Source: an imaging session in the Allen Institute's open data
# Familiar pictures, nothing at stake: how rest and running reshape four visual areas

A mouse that had learned to report changes among eight photographs was shown them again with the reward spout taken away. It was her first such session. She spent most of it sitting still, and now and then ran hard for minutes.

Her visual cortex handled the same pictures differently in these states. At her calmest, primary visual cortex as a whole hardly stirred while a repeated picture was on the screen, then produced a wave of activity as it vanished. While she sat still, cells that fired at a picture's appearance lost half their response after one showing, whereas cells that fired at its disappearance kept theirs. Two groups of cells in different higher areas took turns: one was active while she ran, and the other switched on when she stopped.

## The circuit and the experiment

Primary visual cortex (V1) receives the eye's signals through the thalamus and passes them to a ring of higher areas. One patch in each of three of these was recorded together with V1: the lateromedial (LM), anterolateral (AL) and anteromedial (AM) areas. Excitatory neurons in this 114-day-old female carried the calcium indicator GCaMP6f. They were imaged about 11 times a second at two depths, near 175 and 270 micrometres, in the upper layers that carry much of the traffic between areas. Her head was fixed, and she was free to run on a wheel.

There were 777 cells: 274 in V1, 177 in LM, 129 in AL and 197 in AM. Sixteen further profiles, twelve of them in AM, were left out because they appeared to be dendrites or second views of deeper cells. The tissue between cell bodies, the neuropil, gives a separate signal that pools many axons and dendrites.

For an hour, a picture appeared for 250 ms every 750 ms. It repeated about a dozen times before changing to another. There were 361 changes, and 179 flashes were omitted. Five minutes of grey screen came before and after, and a 30-second film, shown ten times, ended the session. The mouse was still for 71% of the flashes and ran for 25%, at a median of 29 cm/s.

As usual in these layers, responses were sparse and specific. In all, 296 cells (38%) distinguished among the pictures: 42% in V1, 48% in LM, 38% in AM and only 16% in AL. On independent trials, the second-best picture drew about a sixth of the activity drawn by the best. The measurements below come from this one mouse on one day. Other work is cited by name, and none of the proposed mechanisms was tested directly.

## At rest, the population answers late

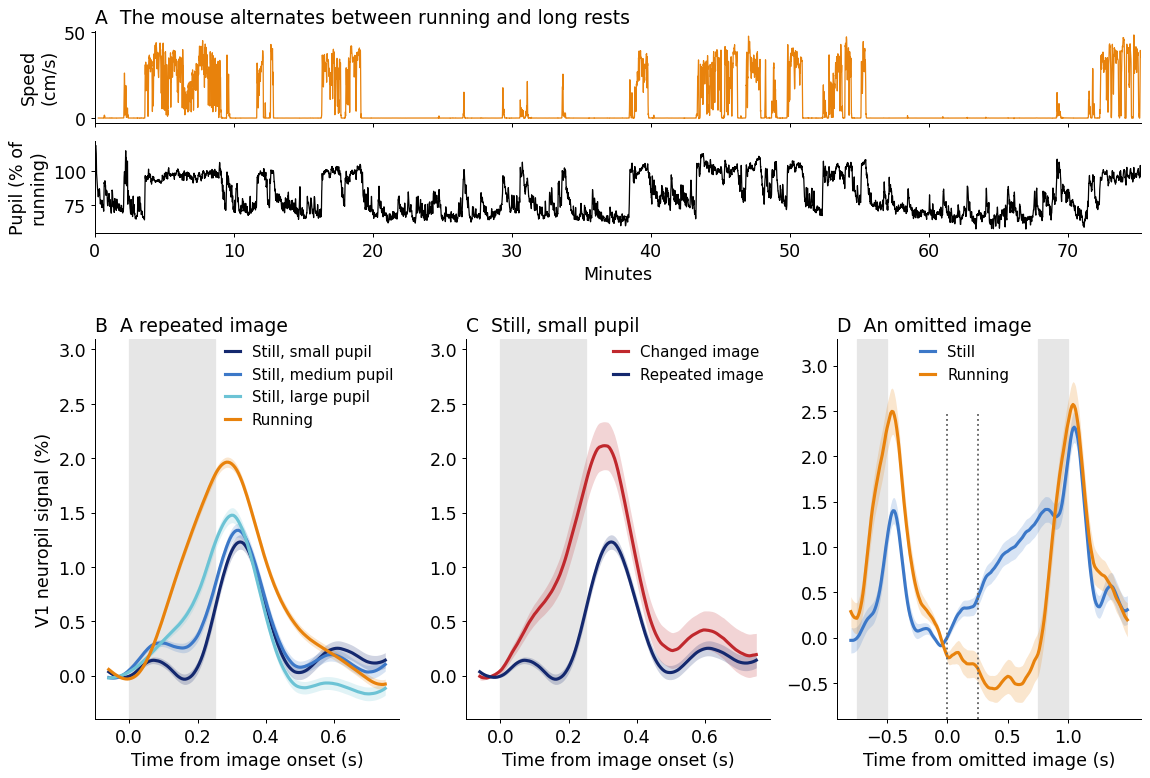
**1. Arousal and repetition set the timing of the pooled response.** The pupil tracked the mouse's state, shrinking in the calmest third of rest to two-thirds of its running diameter (panel A). In that state a repeated picture, on average, barely moved the V1 neuropil while it was visible (panel B; grey bands mark pictures). Between 150 and 220 ms after onset, the signal stood 0.06% above baseline, with individual pictures ranging from 0.5% below to 0.6% above. It reached 0.34% with a medium pupil, 0.68% with a large pupil and 1.32% during running. A later wave, peaking near 320 ms, varied much less, from 1.1% to 1.8%.

The response therefore reached half its height at 255 ms in the calmest state and at 150 ms during running. In LM the shift was from 255 to 120 ms. The pattern appeared in both halves of the hour and survived allowing for eye position. A change of picture restored the early part even in the calmest state, to 1.05% (panel C). By the second flash it was back to 0.13%.

The calm cortex was not blind during this pause. The fastest cells began responding about 60 ms after onset. Early activity across the cells of all four areas identified the picture on 47% of held-out flashes, against 77% during running and 12.5% by chance. Selective cells carried the message while the average stayed flat. Neither the early nor the late part of the pooled V1 signal was much larger in cell bodies than around them, so the cells that produce it remain unidentified.

In the calmest state the V1 signal had three crests, at about 70, 330 and 610 ms, a spacing near 4 Hz. V1 of immobile mice is known to produce a 3–6 Hz rhythm resembling the primate alpha rhythm (Senzai and colleagues, 2019), and familiar stimuli evoke oscillations near 5 Hz (Gao and colleagues, 2021). A plausible reading is that a weakened input triggers inhibition and then a rebound, whereas arousal or a fresh picture supplies enough drive to fill the pause. The late wave began at about 230 ms, with the picture still on the screen, so the picture's disappearance may add to its peak but cannot be its trigger.

**2. A missing picture lets activity climb at rest.** When a flash was omitted in the still mouse, the V1 neuropil rose steadily through the gap, by 1.08 ± 0.13% (mean and standard error, 132 omissions; panel D, where dotted lines mark the missing picture). This is about the size of the response to a real repeated picture. The rise was 0.62% in LM and about 0.3% or less in AL and AM. During running the V1 signal instead fell, by 0.41 ± 0.20% (34 omissions), although the fading response to the previous flash could hide a small climb.

The climb at rest was diffuse. Only 9 of 274 V1 cells rose significantly above their surroundings, and nothing resembled a burst at the moment the picture was due. Electrical recordings in this task likewise show ramps in visual cortex, with no time-locked omission response (Nitzan and Buzsáki, 2025). Those mice mostly ran, so ramps need not be confined to rest.

The simplest explanation is that each flash leaves the resting network suppressed, and a longer gap lets it recover. The V1 neuropil also rose by 1.4% in the half minute after the pictures ended for good, but this single rise came with a widening pupil and was gone within a minute. VIP interneurons, which inhibit other inhibitory cells, ramp up during omissions of familiar pictures (Garrett and colleagues, 2020) and could assist the recovery. They were not recorded here.

## Appearance and disappearance adapt differently

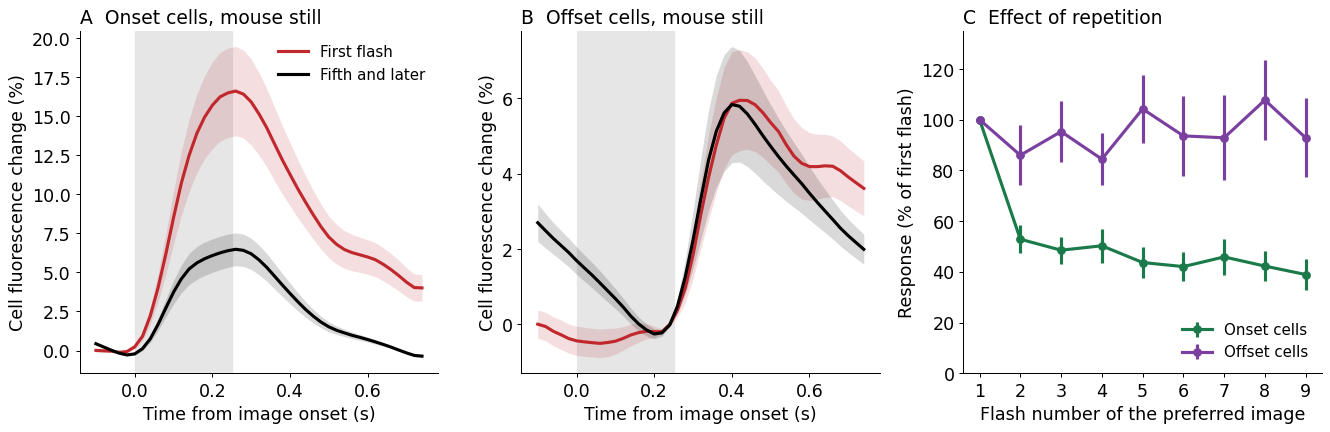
**3. Onset cells fade with repetition, while offset cells in the calm mouse do not.** Of the 296 selective cells, 121 were active mainly while their preferred picture was visible. Another 75 were active mainly after it had gone, rising about 60 ms after its disappearance. The remaining 100 formed a continuum between these onset and offset cells. Timing was a dependable trait, correlating at 0.89 between independent sets of trials in cells selective in both.

In the still mouse, onset cells dropped to 53% of their first response by the second flash, then slid towards 40% (panels A and C). Their first response was 2.5 times their response to the fifth and later flashes (95% interval 1.9 to 3.1). For offset cells the ratio was 1.03 (0.81 to 1.34; panel B, measured from the picture's end). Individually, 39 onset cells significantly favoured the first flash and one favoured repeats. Offset cells split five to five.

Omissions gave a second test. One skipped flash raised the next response of onset cells 1.5-fold, as expected if they were recovering from adaptation. Offset cells gained nothing (0.94-fold). Both contrasts held on trials not used to sort the cells, and with the neuropil fully removed.

The sparing had limits. During running, offset cells did favour the first flash, by a factor of 1.7, and they leaned the same way, by about 1.5, when the mouse was still but her pupil was wide. Their flat average at rest also hid a possible difference between areas, with ratios of 0.65 in V1, 0.83 in LM and 1.4 in AM, from only 22 cells each.

The rapid loss and partial recovery in onset cells fit depression of the synapses that carry a particular picture. Offset cells may instead fire on release from inhibition, which need not weaken in the same way. That is a guess, but the consequence is measurable: in calm rest, the onset population signals both which picture is present and whether it has just changed, while the offset population gives a steady report of what was just there.

## Cells for running, and cells for having stopped

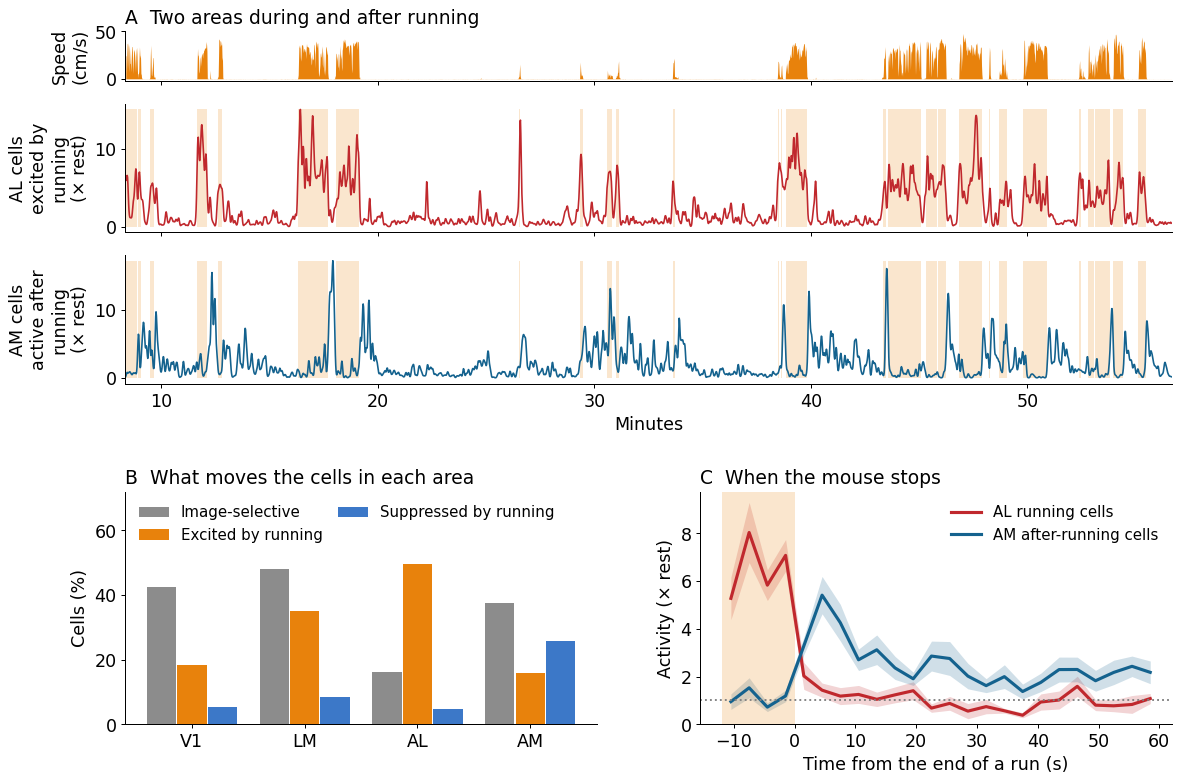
**4. The AL cells followed locomotion more than pictures.** Judged by their calcium transients, running excited 50% of AL cells and suppressed 5% (panel B). It excited 18% of V1 cells and 35% of LM cells, and suppressed 5% and 8%. AL cells picked out in one half of the session were 6.6 times as active during running as during long rest in the other half. Their activity collapsed within about three seconds of a stop (panels A and C).

These cells did not need the pictures. Only 9 of the 64 were picture-selective, and during running the group was as active when a flash was omitted as when it was shown. On the opening grey screen, running, mostly in one long bout, still raised their activity 2.7-fold. Pupil-linked arousal was not enough to explain this, since at similarly large pupil sizes they were 4.4 times as active when the mouse ran. Their signals had the fast rise and slow decay of calcium transients, which argues against tissue movement, and 44 of the 64 remained significant with the neuropil fully removed.

In V1 and LM, running acted mainly as an amplifier of vision. It multiplied the responses of onset cells about 2.5-fold, yet the running-excited cells of these areas gained only 10–20% on the opening grey screen, or 45–80% with the closing one included. Accordingly, running improved the identification of pictures from 125 cells from 21% to 38% in V1 and from 30% to 53% in LM. In AL it moved only from 21% to 24%.

This patch of AL may receive a motor or body-sensation input that can fire its cells without a picture, although the sight of the turning wheel cannot be ruled out. It may not represent the whole area. It also responded poorly to the film, and could lie near a border or view a part of space that the screen covered badly.

**5. A group of AM cells switched on when running ended.** Running suppressed calcium transients most often in AM, in 26% of cells against 16% that it excited. Suppression in AM is known from a large survey (Christensen and Pillow, 2022). Here the suppressed cells also fell to a tenth of their resting activity during running on the grey screen. Weaker suppression may be widespread: with the neuropil removed, about 30% of V1 and LM cells dimmed during running too, though a slight shift of focus could contribute to that.

Less expected was what followed a run. In AM, 27 cells (14%) were more active in the 20 seconds after a stop than during either running or prolonged rest. Only 3–7% of cells in the other areas behaved this way, depending on the measure of activity. AM cells chosen in one half of the session and measured in the other had 0.6 times their resting activity during running, and 3.6 times just after it. The group rose after 17 of 18 stops, peaked at around five seconds and remained at about twice its resting level for most of the next minute (panel C).

These cells need not be timing anything. At a stop, the pupil was still wide, and the eye usually jumped to one side and then crept back over a minute or more. Matching pupil size and eye position cut the after-running excess from 3.6-fold to 1.6-fold. Much of the signal thus belongs to a particular condition, alert but motionless with the gaze displaced. One possible circuit combines slowly fading excitation from arousal with inhibition that ends as soon as the legs stop. Whatever the cause, these AM cells distinguish a recent stop from a long rest, although the wheel is motionless in both.

## What lasts across the hour

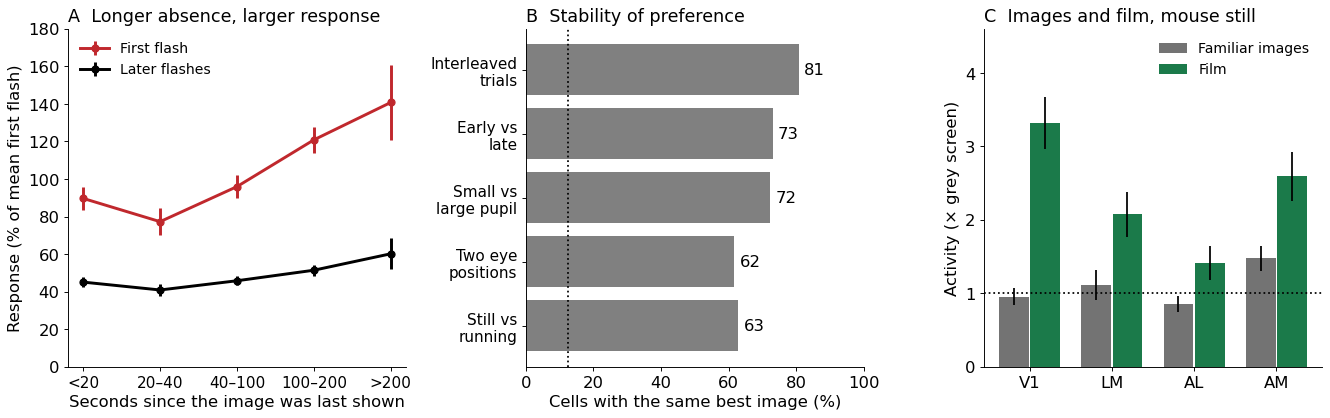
**6. Even a well-known picture leaves a trace for a minute or more.** The mouse had seen these pictures in ten earlier sessions, yet her cells were sensitive to how recently each had appeared. Among selective cells other than offset cells, the first response was about 47% larger after an absence of more than 100 seconds than after one of less than 40 seconds (87 and 143 changes; panel A). This allows for picture identity, running, pupil, eye position and time in the session.

The relation was noisy from trial to trial, with a correlation of 0.20, but it appeared in both halves of the hour and during stillness alone. Later flashes showed a weaker and less consistent effect. By contrast, the number of times the preceding picture had repeated made no difference. Its identity had no clear effect on a cell's response to its preferred picture.

Adaptation here seems to have two time scales. One sets in after a single flash and partly recovers when one flash is skipped. The other outlasts several intervening pictures. A slowly recovering component of synaptic depression would suffice. It also means that the response to a change partly reports how long the new picture has been away.

**7. Preferences shifted at least as much with the eye as with time.** Among the roughly 200 cells that were selective even in the still mouse, 81% had the same best picture in two interleaved sets of trials, which shows the limit set by noise (panel B). Between the first and second half hours, 73% did, so drift was modest. Agreement was 72% between small and large pupils, 63% between rest and running, and 62% between the two halves of the eye's horizontal range.

Single cells told a similar story. At rest the eye's position varied together with pupil size, but with the pupil accounted for, horizontal position still altered the preferred response in about 10% of selective cells, some favouring one direction and some the other. Elapsed time did so in about 6%, where chance would give 1%.

The likely cause of the eye's effect is ordinary geometry. As the resting eye drifts, a different part of the photograph falls on each cell's receptive field. Some apparent instability of tuning in a head-fixed mouse can therefore arise without any change in the circuit.

**8. The quiet cells were able to respond.** Averaged over time at rest, the stream of familiar pictures left V1 cells no more active than a grey screen did, at 0.96 times that level (panel C). LM and AL were also near their grey-screen levels, and only AM was clearly above, at 1.5 times. In the two minutes that the mouse sat still for it, the film raised activity 3.3-fold in V1, 2.1-fold in LM, 2.6-fold in AM and 1.4-fold in AL.

The film reliably drove 286 cells. These included 36% of the cells that had shown no picture preference, nearly the same as the 39% among those that had. A more sensitive measure widened that gap only to 43% against 56%. Fading indicator or failing tissue therefore cannot explain the quiet hour.

Familiar pictures are known to evoke less activity than novel ones (Garrett and colleagues, 2020), and familiarity may contribute here. But the film also moves, never pauses and offers many more patterns, so this session cannot assign the difference to learning. It does show that, at rest, eight well-known pictures redistributed V1 activity more than they added to it. The quarter of V1 cells that were selective in one half of the hour had nearly twice their grey-screen activity in the other half, while the remainder fell to about 0.6 of theirs. This balance belonged to the still mouse. When she ran, the same pictures doubled average V1 activity.

